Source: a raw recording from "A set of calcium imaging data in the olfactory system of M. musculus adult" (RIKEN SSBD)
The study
In vivo two-photon GCaMP imaging at several levels of the mouse olfactory system, comparing activity during nasal airflow (natural breathing, artificial sniffing or continuous flow) and during odors at several dilutions.

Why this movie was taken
It is one recording of many, not chosen for its content; it may be uneventful. It is captioned valeraldehyde 1:10000 with periodic airflow, one artificial sniff per 0.6 s; a companion recording used continuous airflow. Odor, dilution and airflow are inferred from file labels and the series. The cells are given as mitral/tufted cells of the olfactory bulb, the imaged part as dendrites in glomeruli (inferred); GCaMP variant not recorded. Both panels show the same 509 x 24 µm strip (0.66 µm per pixel, enlarged 3x). Top: gray fluorescence, lightly smoothed. Bottom: dF/F against the 41-46 s mean, 4 µm blur: black no change, red +30%, yellow +80%, white +150% or more, blue -25%, cyan -50%. 188 frames, 0.106 s apart, each the mean of 3 scans, cover 41.0-60.8 s of 315 s. Odor onset, first of six presentations, is inferred at about 48 s; its end is not given. No motion or bleaching correction; detector offset not subtracted.

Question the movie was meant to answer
Does fluorescence change along the strip with periodic airflow or around the inferred odor time, and if so where, when and in which direction?

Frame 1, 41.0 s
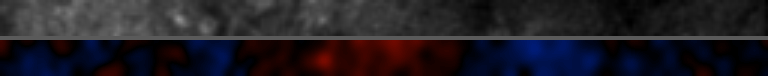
Mitral and tufted cells, the output neurons of the olfactory bulb, are being followed here through GCaMP, probably in the apical dendritic tufts that they send into glomeruli. In each glomerulus, axons of sensory neurons sharing one odorant receptor release glutamate onto these tufts, while periglomerular and short-axon cells shape or suppress the response. Calcium entering during synaptic drive and spikes brightens GCaMP. Other work shows that many sensory neurons also respond to airflow pressure, so sniffing alone can pace the bulb. The experiment asks how a 0.6 s artificial sniff rhythm and then dilute valeraldehyde, an aldehyde, change this activity.

At 41.0 s, about 7 s before inferred odor onset, the tissue departs only slightly and unevenly from its baseline. A stretch roughly 95 µm long in the middle of the strip sits about 5-8% above its own mean, reaching some 15% in one spot, while its neighbour toward the dimmer end sits about 7% below. Both are about the width of a glomerulus, so they may be separate glomerular units, but differences this small are near the noise and do not yet show that either is active. The finer mottling elsewhere is probably mostly noise. One frame cannot show rhythm, and the bright spots in the raw image mark denser or better-labelled processes, not necessarily activity.

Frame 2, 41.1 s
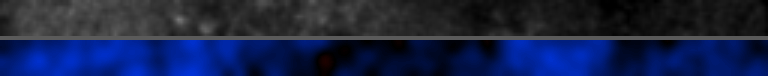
Fluorescence falls everywhere along the strip within 0.1 s, still long before the inferred odor, as the tufts probably leave an airflow-driven peak together. The brighter end drops from its mean to about 15% below it. The unit on the dimmer side of the middle, already some 7% low, sinks to about 16% below, as deep as anywhere, and the middle stretch goes from about 5% above to 4% below.

One reading is that drive from sensory neurons lapses and calcium is cleared. GCaMP6f, for example, decays in about 150 ms in cortical neurons (PMC7378796), so a fall of 10-15% in one frame is within reach if this variant is as fast. The alternative is heartbeat or breathing moving the tissue slightly out of focus. The bright processes keep their places but dim, which fits either reading. The middle stretch stays higher than its flanks, so that regional difference survives the drop. Recurrence every 0.6 s would favour sniffing.

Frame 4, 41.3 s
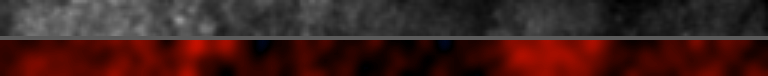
Calcium probably rises in the tufts of selected glomeruli, still well before the inferred odor, as a new burst of sensory input arrives. From the low at 41.1 s, the unit on the dimmer side of the middle, about 65-70 µm wide, climbs from roughly 16% below its mean to about 18% above in 0.2 s. The brighter end goes from about 15% below to 12% above, most strongly around the bright round bodies at its inner edge. The middle stretch moves the same way but much less, from about 4% below to 4% above.

The dimmer-side unit is thus among the most modulated regions. Its sharp, glomerulus-sized edges favour a unit strongly driven by airflow, beside one that is weakly driven in the same direction. A rise over about 0.2 s is plausible for GCaMP. A focus shift returning could also restore the light unevenly, though it would have to respect the border between the two units. One swing does not yet establish a 0.6 s rhythm.

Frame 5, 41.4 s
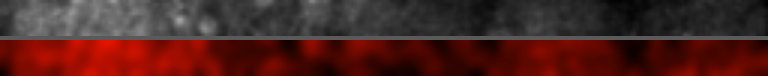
Calcium probably keeps building in the tufts at the brighter end, while the unit on the dimmer side of the middle has already begun to relax. Over about 135 µm, the brighter end climbs from roughly 10% to about 20-25% above its mean, filling in beyond the round bodies that led at 41.3 s. The dimmer-side unit slips from about 18% to 13%, and the middle stretch rises only slightly, from about 4% to 9%.

The two strongly modulated regions are therefore out of step, although peaks one frame apart may mean a lag shorter than the 0.1 s between frames. In juxtaglomerular cells, odor-response onsets spread over about 150 ms and depend mainly on the glomerulus (PMC6397951), through the timing of receptor-neuron input, so staggered drive is plausible. A uniform brightness change would not produce this opposite movement, and the round bodies keep their places, so sideways movement is not the cause. These bodies, about 8 µm across at the glomerular border, are probably cell bodies of superficial tufted or other juxtaglomerular cells. The lag needs to repeat on later cycles.

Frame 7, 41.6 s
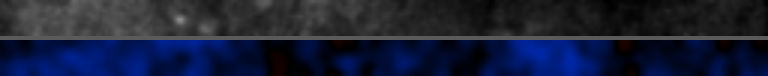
Calcium probably clears from the tufts across most of the strip as airflow-driven input lapses, still long before the inferred odor. The unit on the dimmer side of the middle falls first, reaching its own mean at 41.5 s and about 12% below by 41.6 s. The brighter end is still about 9% above its mean at 41.5 s, then drops to roughly 10% below. The earlier unit thus stays ahead through the decline, supporting a real difference in timing, though within the same cycle. The middle stretch again changes least, slipping only slightly below its mean.

Fluorescence is back near the low of 41.1 s about half a second later and may not have reached its floor, which is compatible with a 0.6 s sniff, but one repeat is not proof. A fall of some 30% in 0.2 s at the brighter end is quick but possible for a fast GCaMP. Both round bodies at its inner edge dim in place, the one farther from the glomerulus slightly more; that leaves room for a small focus shift but does not require one.

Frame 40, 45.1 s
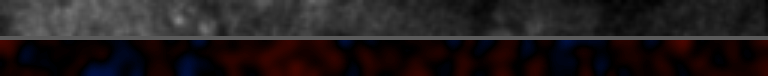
Mitral and tufted tufts are still cycling just before the inferred odor, and the repetition now makes airflow-paced calcium the better explanation. Since 41.7 s the swing has recurred every 0.60 s. Over the latest cycle, fluorescence at the brighter end falls from about 16% above its mean at 44.4 s to 18% below at 44.7 s, peaks again at 45.0 s and is at its mean by 45.1 s. In the companion recording of what appears to be the same tissue under continuous airflow, this 0.6 s component is nearly absent, so heartbeat or breathing movement does not explain it.

The unit on the dimmer side of the middle again leads: it regains its mean by 44.8 s while the brighter end is still low, then peaks near 18% at 44.9 s. Over the pre-odor cycles its lead is only about 30-45 ms, less than a frame. This repeated lag suggests glomeruli with different input latency or local inhibition. The middle stretch swings by only about 6% either way but keeps time with the brighter end, so it is weakly driven rather than silent.

The round bodies hold their places through the swing, arguing against sideways movement. Compared with 41.6 s, the tissue shows no lasting change beyond cycle phase.

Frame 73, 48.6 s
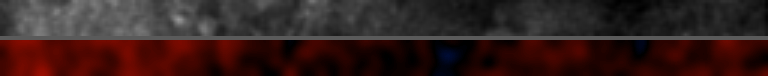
The tufts are still paced by airflow just after the inferred odor onset, with no distinct valeraldehyde response yet. In the latest cycle, the brighter end and the dimmer-side unit fall from about 12-14% above their means at 48.0 s to 18-20% below at 48.3 s, then return to about 12% above at 48.5 s. That is much like the swing before 45.1 s, so the brighter end's present elevation is mainly cycle phase.

The dimmer-side unit again declines first, reaching its mean by 48.1 s and weakening by 48.6 s while the brighter end stays high. The middle stretch stays within a few percent of its mean throughout this cycle. Over the earlier cycles it has followed the brighter end closely in time, so it looks weakly driven by airflow; nothing here shows that it is delayed or held down by inhibition.

Odor may not yet have reached the epithelium, may be too dilute, or may not suit these receptors. A response should exceed the steady swing, either as larger sniff peaks or as elevation that outlasts a sniff.

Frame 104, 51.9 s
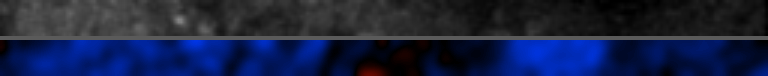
Valeraldehyde has probably reached the receptor neurons, because the tufts of three separate regions have just fired a large, patterned calcium response. Between 48.84 and 48.94 s the brighter end leaps from about 5% below its mean to 96% above and the dimmest end to 78%, while the middle stretch reaches only 26% and catches up one frame later. By 49.15 s the brighter end and the middle exceed 150%, the display limit, and the dimmest end reaches about 125%, with fine dendrites standing out beyond the round bodies. The middle was almost silent to airflow, so its odor tuning is independent of airflow drive. The dimmer-side unit, strongly airflow-driven, gains least, about 30-40% in its core, some of it perhaps light from its neighbours.

The response comes in sniff-spaced waves at about 49.15, 49.7 and 50.3 s. Between the first two, fluorescence stays at least 50% up in the responding regions, so calcium outlasts the sniff. The third wave is weaker at the brighter end (112%) and the dimmest end (80%), and the middle gives none, falling from 74% to about 20%. Thinning odor, receptor adaptation or recruited inhibition could each end it; the middle drops out first.

By 50.75 s everything is near or below its mean. Airflow cycles resume, yet larger than before: the brighter end peaks at 34% and then 45%, the dimmest end at 26% and 23%, while the dimmer-side unit returns to its usual 12-14%. Residual odor may be adding to each sniff. In other work, small transients just after odor were put down to odorant not fully cleared from the nose (PMC6597857). At 51.9 s all regions are low again.

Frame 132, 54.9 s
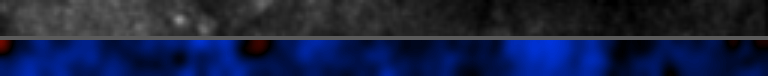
Airflow still paces the tufts, and the selectively enlarged sniff responses that followed the main odor response have first grown and then begun to shrink. Averaged over the brighter end, peaks climb from about 53% above the mean at 52.1 s to 60% at 53.4 s, then ease to 47% at 54.6 s, with hotter patches inside it. The dimmest end follows the same course, about 29%, 36% and 31%. The dimmer-side unit peaks at only 13-17%, its usual airflow level, and the middle stretch, so strongly odor-driven earlier, is back to about 5%.

Residual valeraldehyde in the nose could be adding drive to each sniff, but simple washout should only decline. The growth over several sniffs suggests that receptor neurons or the bulb are also recovering from adaptation or inhibition left by the large response. In the companion recording with continuous airflow, the brighter end dips about 15% below its mean after the odor response, and no enlarged rhythm follows, so sniff pulses are probably needed to bring this second phase out.

By 54.8 s the dimmer-side unit is below its mean while both enhanced regions remain above theirs, partly because they have farther to fall. The troughs at the brighter end, about 5-10% below its mean, are shallower than the earlier 15-20%, so a little calcium may carry over between sniffs.

A small bright structure beyond the round bodies, already visible before odor, also swings with the sniffs and stays near its mean at the troughs. It is probably an odor-responsive process of these cells rather than something that drifted into view.

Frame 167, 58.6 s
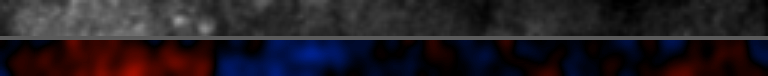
The enlarged sniff responses persist about 10 s after the inferred odor onset but are fading, so the extra drive is being lost or the tufts are adapting. Averaged over the brighter end, peaks decline from about 50% above the mean at 55.2-55.7 s to 37% at 58.2 s, and at the dimmest end from about 29% to 20%. The dimmer-side unit still peaks at 14-20%, as before odor, and again falls first. Because that unit keeps its swing, weaker airflow or bleaching does not explain the decline. Clearing of residual valeraldehyde is a natural reading, though slow recovery of inhibition or of receptor neurons could do the same.

In the latest full cycle the brighter end climbs from about 10% below its mean at 57.9 s to 23% above within 0.1 s, peaks at 58.2 s and is below its mean by 58.5 s. By 58.6 s the next sniff's input is arriving: the brighter end is already about 7% above its mean, while tissue just beyond the round bodies is 5-9% below. That sharp border suggests separate glomerular units with different latency or inhibition. The middle stretch rises about 11% at 58.2 s, so it is still weakly driven.

The small bright process beyond the round bodies continues to rise and fall with the sniffs.

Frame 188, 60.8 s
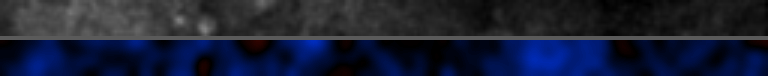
The tufts are still responding selectively to each sniff as the recording ends, almost 13 s after the inferred odor onset, with the enhancement now modest and roughly level. From a low about 15% below its mean at 60.3 s, the brighter end passes its mean by 60.4 s, reaches 31% at 60.5 s and 33% at 60.6 s, and is below its mean by 60.8 s. The last four peaks there, 30-34%, are still about twice the pre-odor swing, and the dimmest end at about 20% is likewise about double. The dimmer-side unit peaks at 60.5 s near 17%, its ordinary airflow level, and again declines first. The middle stretch barely passes its mean and stays weakly driven.

Troughs at the brighter end are back near their pre-odor depth while its peaks remain enlarged, so the lasting change sits within each sniff rather than in tonic calcium. A residue of valeraldehyde adding to airflow drive would do this, as would a slow change in inhibition or bulb state. The steady dimmer-side unit and stable cell positions make a general focus change unlikely. One presentation without a recorded offset cannot settle the cause.

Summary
Mitral and tufted tufts in glomeruli receive input from receptor neurons, which GCaMP probably reports as calcium. From 41.0 s the tufts followed airflow at 0.60 s per cycle. The unit on the dimmer side of the middle led the brighter end by about 30-45 ms, and the middle stretch was weakly modulated but in step.

From 48.9 s three regions gave the main response, probably to valeraldehyde: the brighter end, the middle stretch and the dimmest end. The first two exceeded +150%, the display limit, and the dimmest end reached about +125%. The middle lagged by about a frame and gave two sniff-spaced waves, whereas the other two gave three, the third weaker. Calcium stayed at least 50% up between the first two waves, and all regions were near or below baseline by about 50.75 s. The dimmer-side unit gained least.

A second, weaker phase followed. Sniff peaks averaged over the brighter end grew to about 60% at 53.4 s and then declined to about 33% by the end, and at the dimmest end from 36% to about 20%. The middle and dimmer-side unit returned to their ordinary airflow swing.

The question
Yes, on both counts. Fluorescence rises and falls every 0.6 s, before odor by about 17% either way at the brighter end and in the dimmer-side unit, 10% at the dimmest end and 6% in the middle. In the companion recording of what appears to be the same tissue under continuous airflow this rhythm is nearly absent (about 1% or less), which ties it to the airflow pulses.

Around the inferred odor time, fluorescence rises strongly in three regions from 48.9 to about 50.7 s. The companion shows a response in the same places, smaller in the middle, without the enlarged rhythm afterwards. Sideways movement was about 0.15 µm and the dimmer-side unit kept a steady swing, so drift and bleaching do not explain these changes. The odor is still inferred from the label and from one presentation in each condition.

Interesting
1. Airflow drive and odor drive are separable among glomeruli. The dimmer-side unit is strongly airflow-driven but gains little from odor, while the middle stretch is nearly silent to airflow yet among the strongest odor responders. I am confident of the pattern, less so that each region is one glomerulus. Map glomeruli, and vary flow and odor independently across all six presentations.

2. A 1.8 s strong response gives way to about 10 s of enlarged sniff peaks that first grow, then fade. Under continuous airflow the brighter end instead dips about 15% below baseline. Residual odor, recovery from adaptation and altered inhibition could combine; washout alone should not grow. I am confident of the course, unsure of the cause. Measure odor at the nose with a photoionization detector, repeat with blank air, and image receptor-neuron terminals.

3. The middle stretch starts later and drops out one wave before its neighbours. This could mean a higher odor threshold, faster receptor adaptation or recruited periglomerular inhibition. I am confident of the timing, to within one frame; display saturation hides the highest values. Vary odor concentration and duration, and block GABA receptors locally.

